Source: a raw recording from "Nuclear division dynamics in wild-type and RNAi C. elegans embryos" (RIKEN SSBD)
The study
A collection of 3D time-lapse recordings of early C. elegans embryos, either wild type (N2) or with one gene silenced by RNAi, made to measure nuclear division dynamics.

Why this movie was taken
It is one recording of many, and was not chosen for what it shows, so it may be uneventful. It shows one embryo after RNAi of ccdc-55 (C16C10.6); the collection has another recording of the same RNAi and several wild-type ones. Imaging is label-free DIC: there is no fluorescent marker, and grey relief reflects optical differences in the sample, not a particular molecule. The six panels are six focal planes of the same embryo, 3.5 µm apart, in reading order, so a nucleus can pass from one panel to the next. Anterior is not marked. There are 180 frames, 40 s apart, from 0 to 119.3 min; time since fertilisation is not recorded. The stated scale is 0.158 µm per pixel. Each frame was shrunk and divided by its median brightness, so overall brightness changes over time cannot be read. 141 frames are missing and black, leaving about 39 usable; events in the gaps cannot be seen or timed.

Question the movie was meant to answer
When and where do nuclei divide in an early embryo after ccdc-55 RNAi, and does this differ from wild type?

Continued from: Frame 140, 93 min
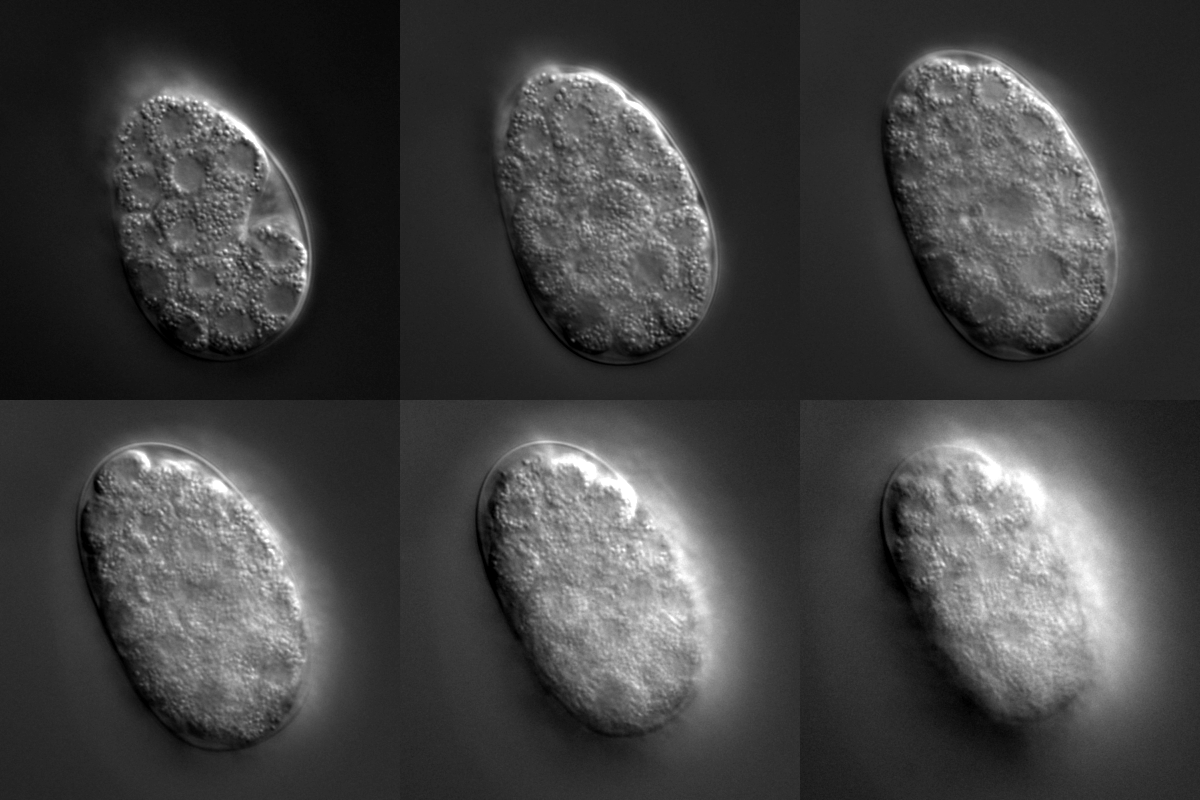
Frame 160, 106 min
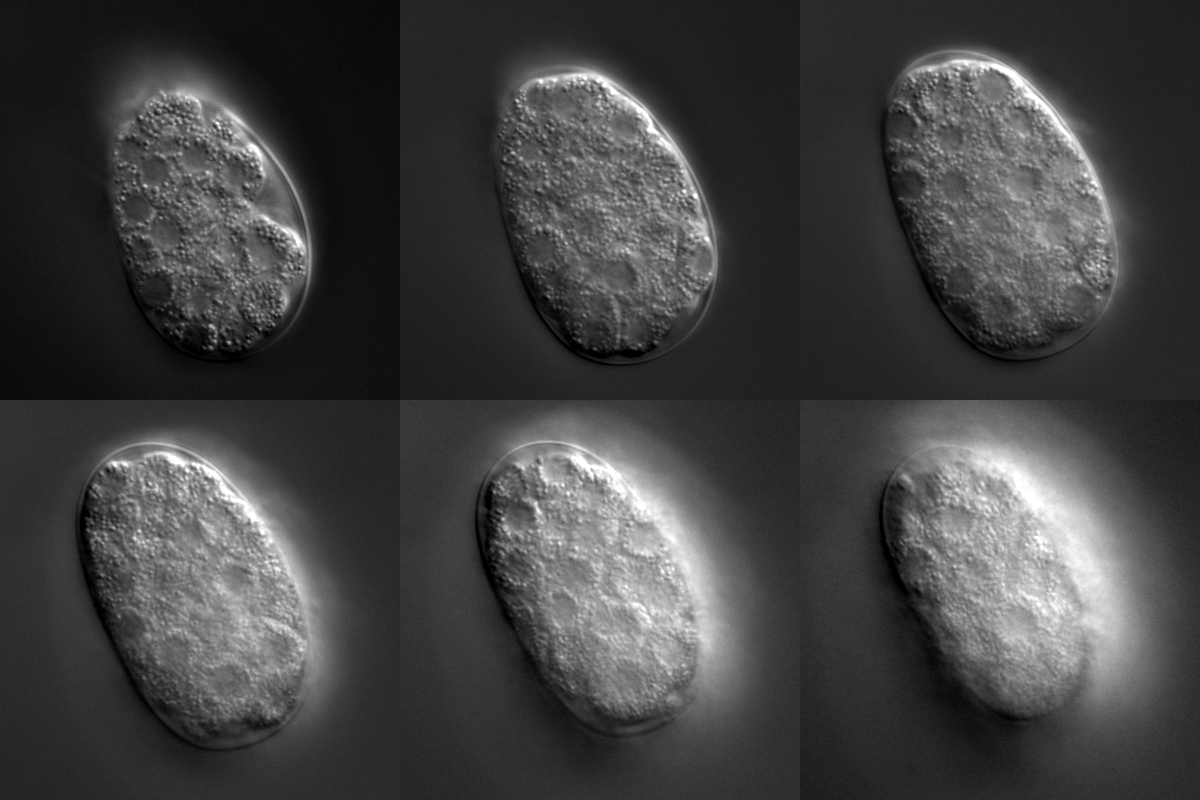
The two presumed E daughters have probably divided, and the AB descendants have returned to interphase after their fifth round. Both large interior nuclei were still present at 93 min and had lost their outlines by 97 min, leaving diffuse granule-poor areas, as expected once the envelopes break down and spindles form. Smaller round nuclei now occupy that region over several planes, though exact sisters cannot be traced. E itself divided near 57 min, so this cycle of roughly 40 minutes matches published wild type, 40 to 42 minutes for Ea and Ep against 22 to 24 for the MS daughters (PMC4152275). Both E daughters entered mitosis after Ea had moved inward, consistent with ingression before division. They did so 88 to 93 minutes after the first furrow, against about 83 to 85 in two wild-type embryos, a small lag that temperature could explain.

In the deep anterior, clefts had closed by 97 min, and compact nuclei are now clearer and more numerous. The flank cleft beside the E region was widest at 97 to 99 min and is now narrowing. Near it, a broad clear nucleus among the presumed MS granddaughters has been replaced by two smaller ones since 99 min, so MS descendants have possibly divided again.

On the posterior flank, one cell that had a sharp nucleus at 97 min is now rounded and packed with granules, and its neighbour has a broad, soft clear area. They may be in mitosis, but displacement in depth is possible.

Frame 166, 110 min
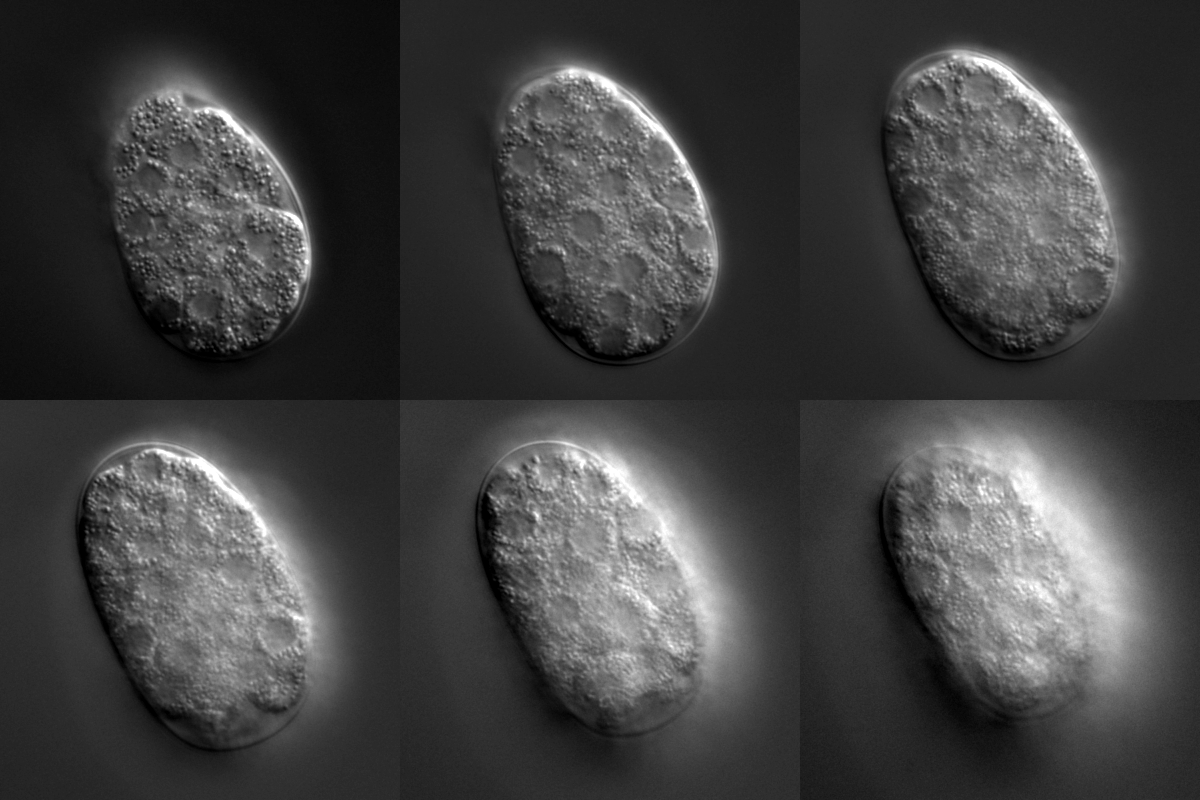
The embryo is now largely in interphase, with many nuclei rounder and sharper than at 106 min. In the upper planes, small or blurred clear areas have become round nuclei in evenly spaced cells, and the deepest anterior cells also show clearer nuclei. Nuclear import after envelope re-formation probably drives this. The flank cleft beside the E region has closed to a shallow notch, consistent with falling tension and renewed adhesion, and perhaps with neighbours spreading over the gap.

On the posterior flank, a round nucleus now sits close to where a cell looked packed with granules, and its neighbour's broad clear area has gained a sharp outline one plane deeper. These cells have either left mitosis or shifted in depth; the gap does not show which.

Fluid space has opened at the posterior end in the middle planes, so cells there have repacked. Inward movement during gastrulation could contribute, but no further cell can be followed inside over these four minutes. No new division round is evident about 17 minutes after the fifth AB round was seen, which is compatible with the wild-type lengthening of cycles; no ccdc-55 RNAi defect is clear.

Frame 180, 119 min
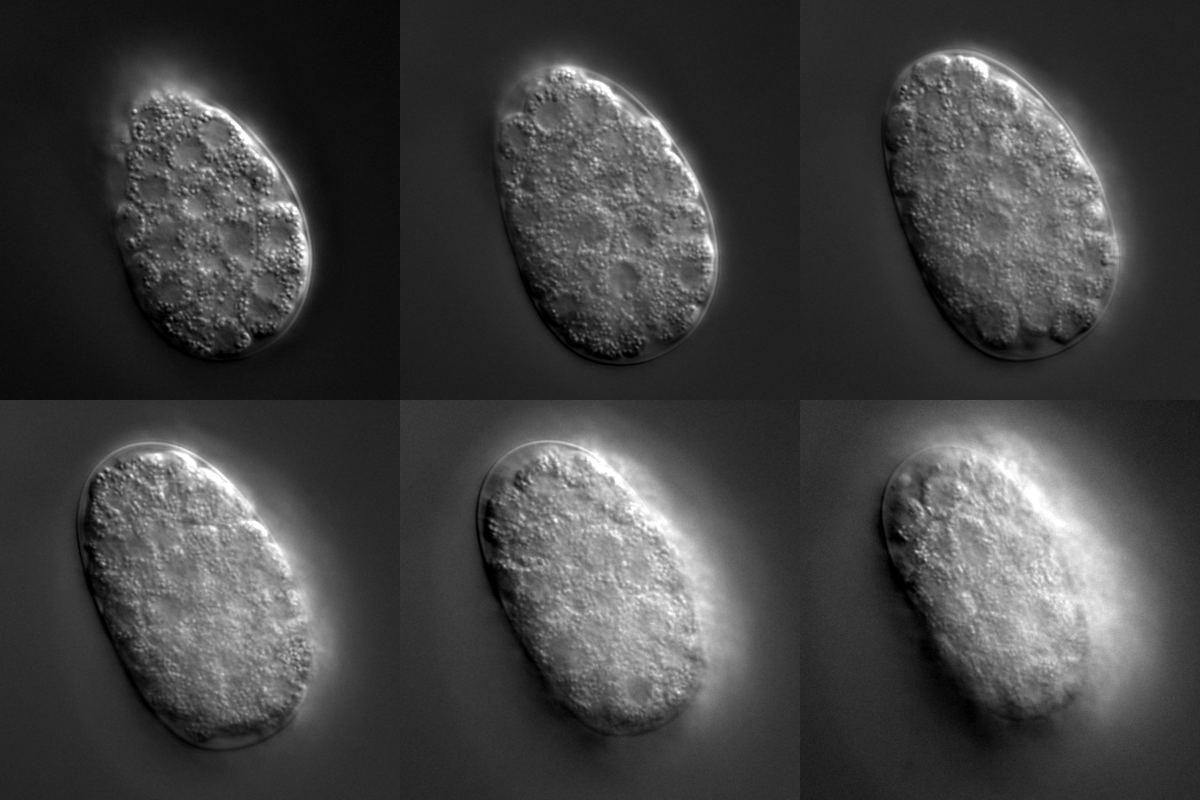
Another wave of division has begun or just passed, and it is patchier than the earlier ones. Most deep and middle-plane nuclei that were sharp at 111 min have gone or blurred by 118 min, including the deep anterior one. Near its position there is now a clear area ringed by granules, either a nucleus shifted in depth or a cell in or leaving mitosis. About 26 minutes after the fifth AB round was seen, this probably includes the start of the sixth.

On the posterior flank, the large nuclei have been replaced by small, rounded cells parted by fresh clefts, probably new daughters. C descendants are likely candidates, roughly 35 minutes after their last division, but D or AB cells are possible.

Many upper-plane cells keep round, sharp nuclei, so lineages are out of step, as in wild type. The fluid space at the posterior end has partly refilled as cells repacked; no inward movement beyond the earlier shift of Ea can be followed.

No failed division is seen by the end. At the steps that could be timed, this embryo runs a few minutes later than two wild-type recordings, which two embryos and unknown temperatures cannot tie to ccdc-55 RNAi.

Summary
This embryo uses maternally loaded cell-cycle, spindle and polarity machinery to divide rapidly, with each lineage keeping its own clock. The zygote's pronuclei were joined at 0 min and it was in cytokinesis by 5 min. Two cells, AB the larger, were present at 9 min. AB lost its nucleus by 17 min while P1's was intact; P1 was in cytokinesis at 21 min and four interphase cells were present at 26 min. The AB lineage divided again by 33 min, at 47-49 min, between 63 and 69 min and around 93 min, and probably began another round near 118 min, so its cycles lengthened. EMS divided at 36-39 min and P2 by 46 min. Presumed MS and E followed at 54-57 min, C by about 61 min, P3 probably by 69 min, MS daughters near 77 min, at least one C daughter by 85 min and E daughters after 93-97 min. Before that, Ea's nucleus moved inward, probably gastrulation ingression. Cells rounded at division and flattened afterwards, probably through changing cortical tension and adhesion. Lineage names after eight cells are inferred.

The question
The movie answers this largely for early divisions. Order matches wild type: AB before P1, AB daughters before EMS and P2, then AB, MS and E, C, and probably P3. The first division was unequal (AB about 57% of cell area in a middle plane) and the EMS spindle anterior-posterior. No failed segregation or cytokinesis was seen. Measured from the first furrow, timing lags two wild-type embryos slightly: P1 furrow at 16 min against 14-15, MS nuclear loss at 47-49 against 43-44, E daughters' nuclear loss at 88-93 against 83-85. The lag is small and the gaps blur it. One embryo, unverified knockdown and unknown temperature mean it cannot be assigned to ccdc-55 RNAi. From 69 min, crowding leaves only approximate waves.

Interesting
First, presumed E daughters waited about 40 minutes to divide, against roughly 20 for MS daughters, and Ea's nucleus moved about 10 µm from the flank and at least one focal plane deeper between 61 and 93 min while surface neighbours stayed. In wild type, high WEE-1.1 in E, induced by P2 signalling, lengthens this cycle, and losing wee-1.1 does not prevent gastrulation (PMC4152275). I am fairly sure of the movement, less of the lineage, and closure over Ea was not seen. Membrane and end-1 reporters with complete tracking would test it.

Second, fluid spaces followed different clocks. Anterior spaces opened as AB cells rounded (49, 93 min) and narrowed afterwards, but a cleft on the flank Ea had left grew until 97-99 min and closed by 110 min. The first may reflect mitotic rounding, the second ingression pulling cells apart; both causes are guesses. Imaging myosin and HMR-1/cadherin would separate them.

Third, the slight lag is shared: in the other ccdc-55 RNAi recording, MS still had its nucleus about 49 minutes after the first furrow. A mild effect of RNAi is possible, but so is a cooler slide, since the recordings were made at different times. Temperature-controlled RNAi and control embryos side by side, with knockdown confirmed, would decide.

